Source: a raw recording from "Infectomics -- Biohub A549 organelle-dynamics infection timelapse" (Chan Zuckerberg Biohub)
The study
Live A549 human lung adenocarcinoma cells carrying fluorescent reporters are imaged over time on Mantis, a combined label-free and light-sheet microscope. With this marker, the archive holds 45 dengue fields (MOI 5, five wells) and 9 uninfected control fields (one well).

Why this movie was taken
It is one dengue field (MOI 5) from a systematic collection on organelle dynamics during infection; it was not selected for what it shows. Left panel: fluorescence, with G3BP1 in green (a cytosolic protein that can gather in stress granules) and the viral infection reporter pAL40 in magenta. From general knowledge, not the record, such flavivirus sensors are anchored in the endoplasmic reticulum and are designed to move into the nucleus if cut by the viral protease. Right panel: label-free phase of the same field, one plane. 67 frames, 30 min apart, from 5 to 38 h after infection (taking the archive's 'hours post perturbation' as the first frame); 0.227 µm per pixel. Fluorescence is a projection that may not span the full cell depth, shown at gamma 0.7 with fixed contrast; bright parts can saturate. Bleaching, drift and focus are uncorrected.

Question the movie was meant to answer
Do the distributions of G3BP1 and the infection reporter, and the cells' appearance, change over this period after dengue virus is added, and if so when and in which cells?

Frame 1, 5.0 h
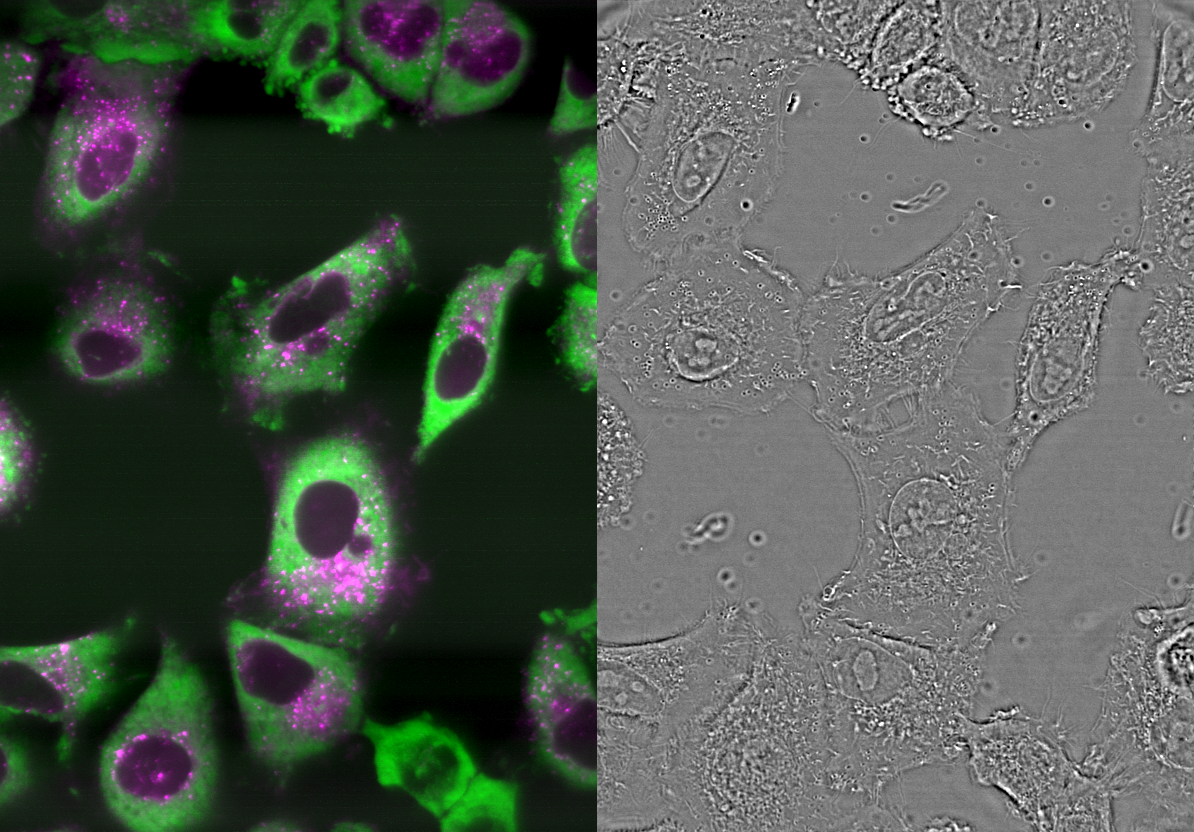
These A549 cells are lung epithelial tumour cells in the first hours of a dengue challenge. Dengue enters by endocytosis, and its RNA is translated at the endoplasmic reticulum (ER), where the viral protease cuts the polyprotein and replication compartments form. The reporter should register that protease by leaving the ER for the nucleus. G3BP1 is an RNA-binding protein that stays dispersed while translation runs. When initiation stalls, for instance after PKR senses double-stranded RNA, released mRNA can drive it into stress granules; in other studies dengue often suppresses this response.

At 5 h the cells look unstressed. G3BP1 fills the cytoplasm smoothly and is excluded from nuclei, with no obvious granules. Most cells are spread and attached, with intact nuclei and nucleoli in phase. The reporter sits largely in puncta beside the nucleus, densest in the central cell, rather than in an even ER network; these are perhaps Golgi, endolysosomes or aggregates. The central cell also has a small G3BP1-free body beside its nucleus, possibly a micronucleus or vacuole.

Several nuclei, notably in the upper cells, already carry reporter signal. This early, it may reflect uneven expression, leak or overlying cytoplasm in the projection, so infection must be judged by each cell's change from its own baseline.

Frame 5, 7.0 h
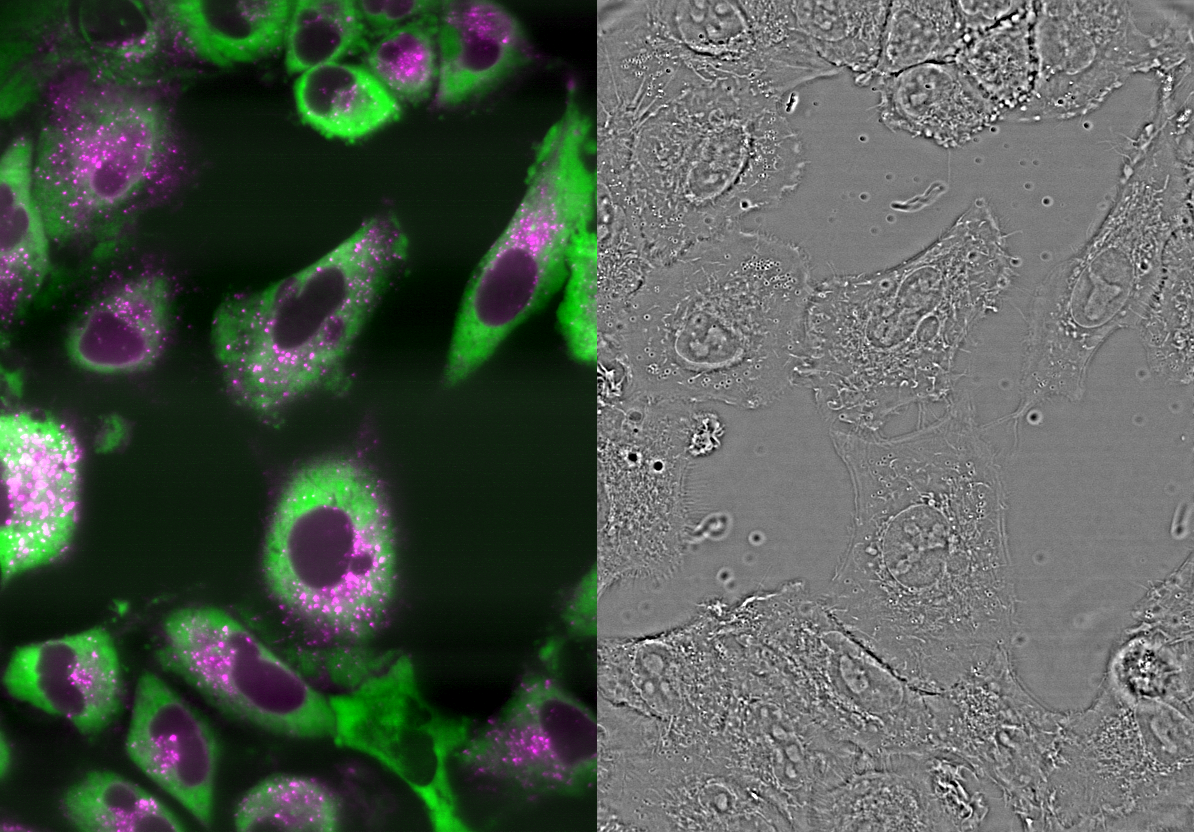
The cells are still cycling and moving, with no visible stress response two hours on. The lower-left cell rounded up by 5.5 h, and G3BP1 flooded its former nuclear space, as expected once the nuclear envelope breaks down in mitosis. By 6 h it had become two daughters, which rebuilt G3BP1-excluding nuclei and flattened by 7 h, each inheriting reporter puncta. One of the reporter-rich upper cells rounded at 6 h and apparently also divided. So at least some cells keep enough biosynthesis and cytoskeletal control to finish division, though this does not show they are uninfected.

Mitosis mixes nuclear and cytoplasmic reporter, so these daughters need new baselines. In the central cell, the puncta spread from their cluster to surround more of the nucleus, more like mobile vesicles than fixed aggregates; its nucleus gained no clear reporter signal. A puncta-rich cell crawled in at the left edge. G3BP1 remains diffuse, without convincing stress granules.

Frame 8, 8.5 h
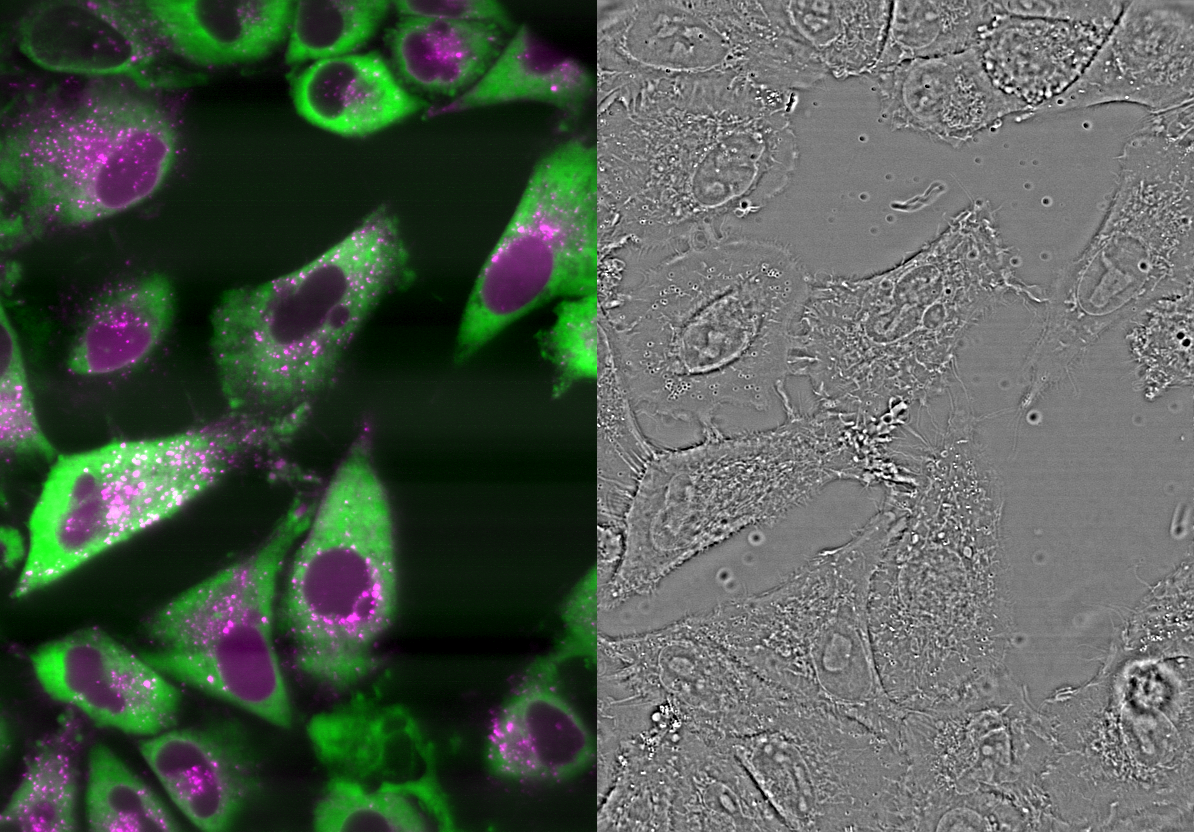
Reporter is accumulating in the nuclei of some cells but not others, the first change here that could report viral protease activity. Nuclear signal roughly doubles or triples since 5 h in the small cell at left, the elongated right-hand cell and the cell below-left of the central one. In the upper-left cell, overlying puncta still hide whether the nucleus itself has gained. The cell above the central one keeps a dark nucleus, and the central cell gains only modestly, which argues against a field-wide brightness drift. Cleavage of reporter at the ER followed by nuclear import would fit, and in other work a similar ER-anchored sensor began entering nuclei about 8 h after dengue infection (PMC9640912). Overlying cytoplasm or rising expression remain alternatives until the signal proves sustained. Puncta persist in these cells, so any release is partial.

Motility remains vigorous. The puncta-rich left cell moves in and elongates behind a ruffling, probably actin-driven front, reaching its central neighbours by 8.5 h, while the central cell tapers and its puncta gather around the nucleus and its small satellite body. G3BP1 stays diffuse; bright spots in the left cell coincide with reporter puncta, so they are not evidence of stress granules.

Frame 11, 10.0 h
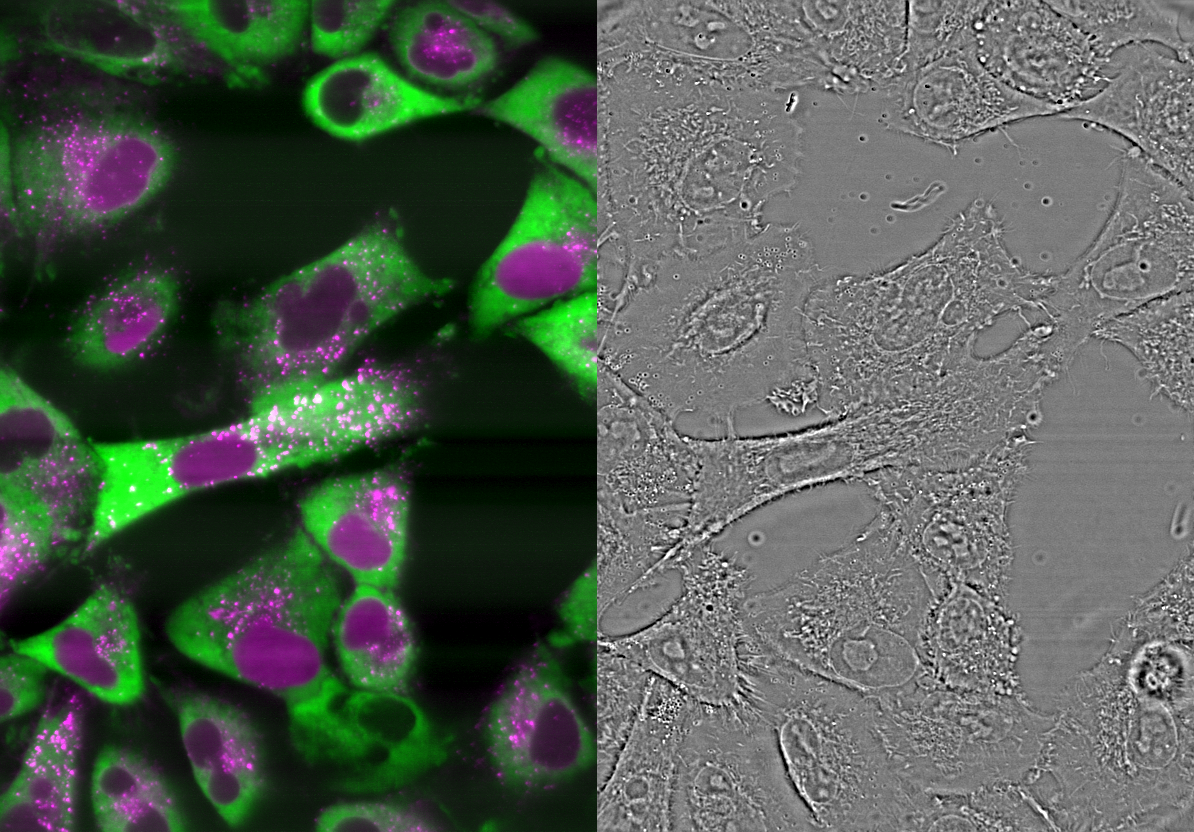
The central cell completes mitosis in about an hour, so this dengue-exposed cell still has working division machinery. By 9.0 h it has rounded on retraction fibres, G3BP1 fills it, and reporter puncta sit on both sides of a clear central band, probably the spindle midzone or chromosome plate. Two daughters are spreading by 9.5 h, so the puncta were shared out between them. Their nuclei now carry more reporter than the parent's did, but nuclei reassembling around mixed cytoplasm could trap it without protease cleavage. The satellite body is no longer distinguishable.

Stronger evidence for reporter release comes from cells that did not divide: the neighbour below-left keeps gaining even nuclear signal, and the right-hand cell sustains its own. The migrating left cell's nucleus also brightens as the cell stretches under or along its neighbour, while the cell above stays comparatively dim. That fits uneven protease activity, though expression differences remain possible. G3BP1 shows no convincing stress granules.

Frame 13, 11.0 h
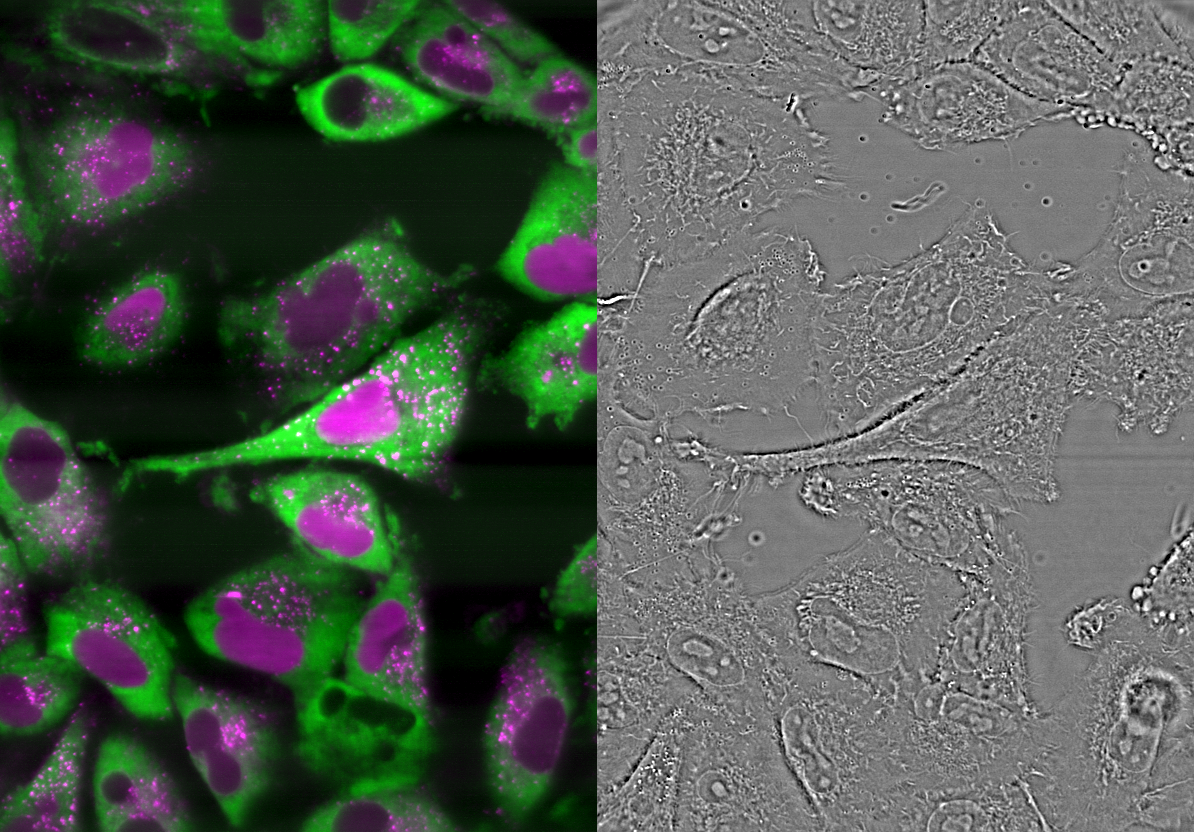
The migrating left cell now gives the clearest sign of reporter release so far. Its nucleus goes from dimmer than the surrounding puncta at 10.0 h to strongly and evenly filled by 11.0 h, without dividing, so mitotic mixing cannot explain it. Cytoplasmic G3BP1 does not brighten in parallel, so cell thickening alone is an unlikely cause. Viral protease cutting ER-anchored reporter, followed by import, would fit, although infection is not independently confirmed. Puncta persist, so much reporter remains unreleased or trapped in vesicles or aggregates.

Meanwhile this cell hauls its body forward: it broadens at the front, carries its nucleus along and thins its rear to a tail, probably by actomyosin contraction. Early reporter release therefore coexists with active motility.

Both daughters spread, and the upper one's nucleus brightens further, which is harder to attribute solely to trapping at mitosis. The cell above the migrating one stays dim in its nucleus. G3BP1 remains diffuse, with no convincing stress granules.

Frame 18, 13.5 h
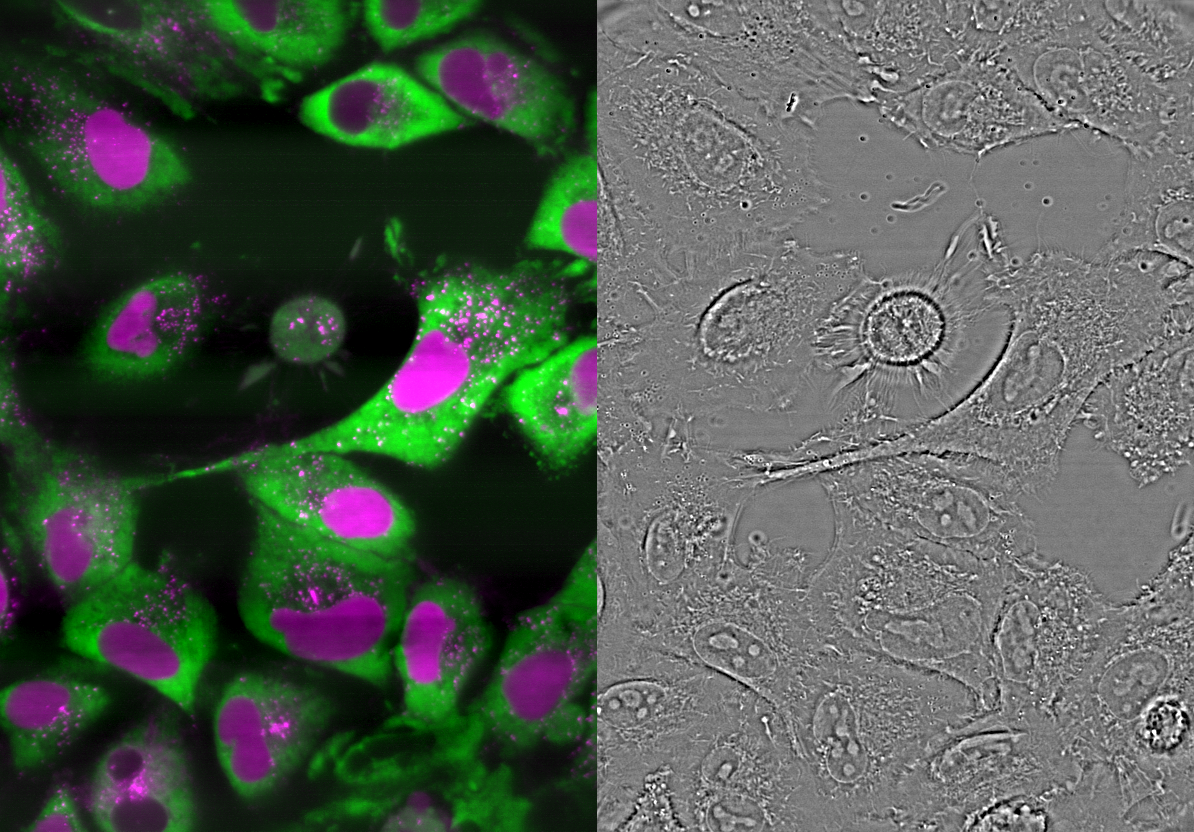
Reporter release is spreading and deepening in several attached cells. The migrating cell's nucleus stays intensely filled, near saturation, so its gain was no transient. The upper daughter's nucleus climbs steadily for hours after division, and the upper-left cell's nucleus also brightens. The cell at the left edge and the one at lower right begin filling previously darker nuclei. The bright-bodied upper cell with the dark nucleus and one at the bottom do not follow, so the rise is cell-specific, as expected from unequal onset of protease activity, though not proof of infection.

The cell above the migrating one, whose nucleus had gained modestly, rounds between 13.0 and 13.5 h. It hangs on retraction fibres, and its nuclear reporter is lost into the cell body, suggesting mitotic envelope breakdown. Death-related rounding remains possible; its low G3BP1 signal may just reflect height outside the projection. Its migrating neighbour keeps a thin tail. G3BP1 elsewhere remains diffuse, without convincing stress granules.

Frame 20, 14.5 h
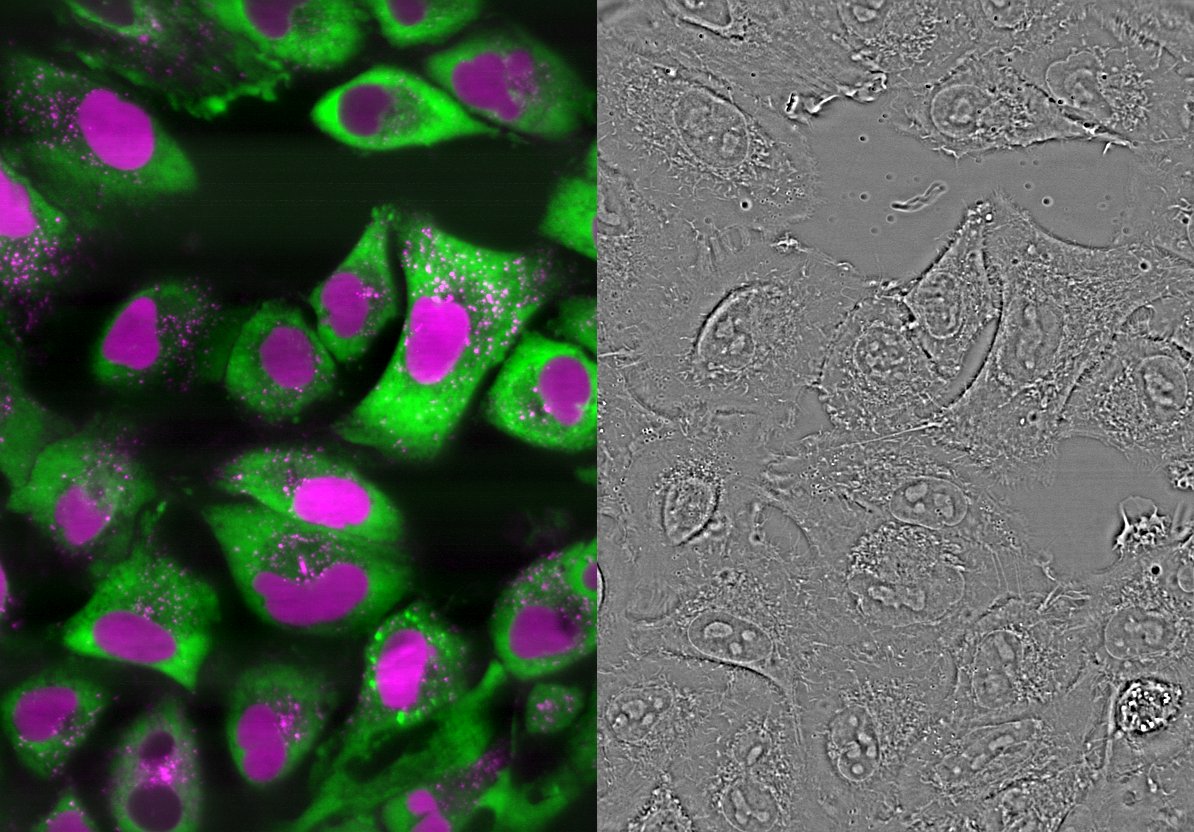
The rounded cell was in mitosis, not dying. By 14.0 h it had become two daughters, and by 14.5 h both are spreading with larger, G3BP1-excluding nuclei. Their G3BP1 signal recovers as they flatten, so its dimness at 13.5 h was probably height outside the projection. Their nuclei gain reporter between 14.0 and 14.5 h, suggesting import into rebuilt nuclei, although mitotic mixing may have supplied the pool without protease cleavage.

The migrating cell pulls in its long tail by 14.0 h and broadens, probably by releasing rear adhesions under actomyosin tension. Its nucleus stays filled with reporter, so sustained release has not stopped movement.

The lower of the two daughters from the 9.0 h central division now has several bright G3BP1 foci around its reporter-filled nucleus. They were absent at 14.0 h and lack matching reporter, making them the first stress-granule candidates. Surface folds or blebs remain possible, and persistence must be tested; elsewhere G3BP1 stays mostly diffuse.

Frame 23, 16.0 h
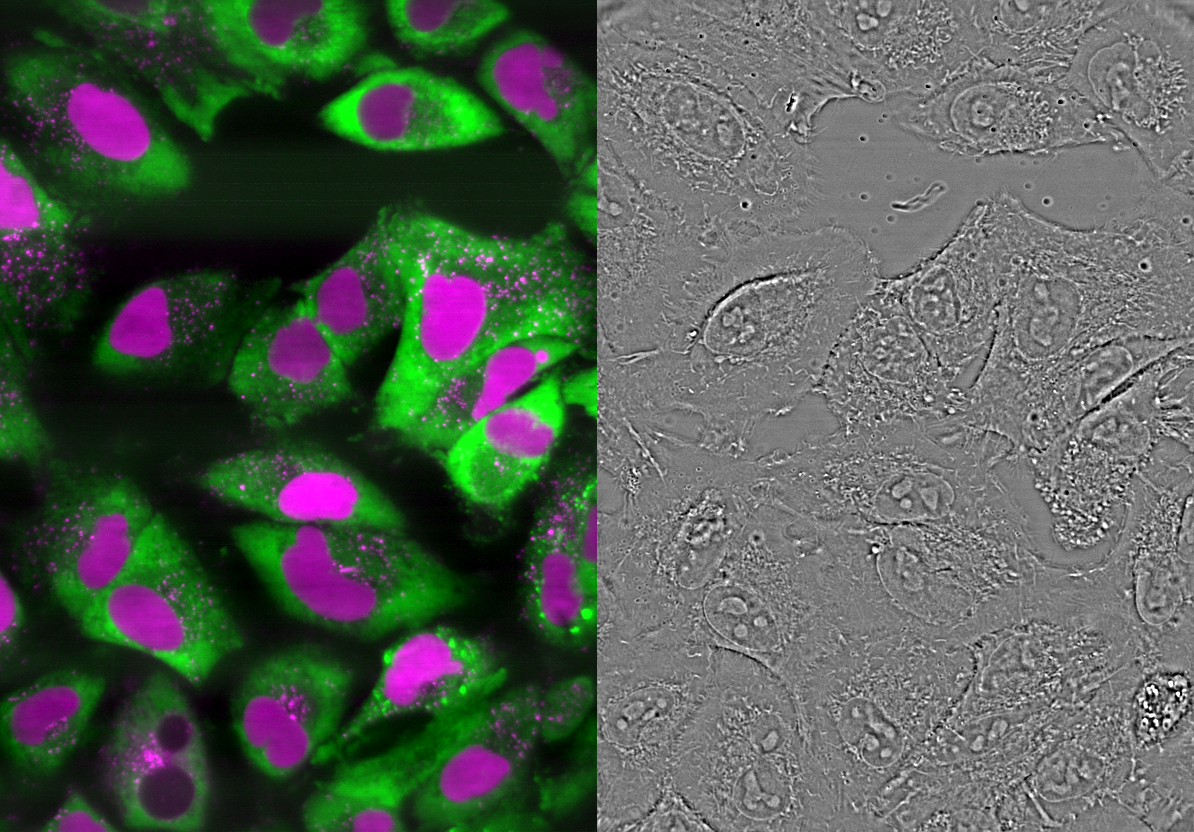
G3BP1 is now condensing in two cells, which makes a stress-granule response more likely. In the lower central daughter, the foci fade by 15.0 h, a few remain at 15.5 h, and larger, brighter ones ring the nucleus at 16.0 h. The cell at the right edge, still diffuse at 15.5 h, gains sharp foci by 16.0 h as its body and nucleus narrow. Both nuclei carry reporter, strongly in the first cell. Stalled initiation, perhaps through PKR sensing viral RNA, could assemble granules that dissolve as translation recovers. Such cycling is known in hepatitis C virus infection (PMC4996823), and dengue gave a few sporadically oscillating granules in hepatoma cells, although it usually suppresses them (PMC5225315). Peripheral folds or blebs in contracting cells are not excluded.

Release of reporter does not by itself predict foci: the migrating cell and the upper central daughter keep filled nuclei with diffuse G3BP1. The bottom cell's two nuclear-like compartments still exclude reporter. Meanwhile the right-hand cell crawls into the gap, and a neighbour with a reporter-filled nucleus and small nuclear bleb or micronucleus squeezes in beside it.

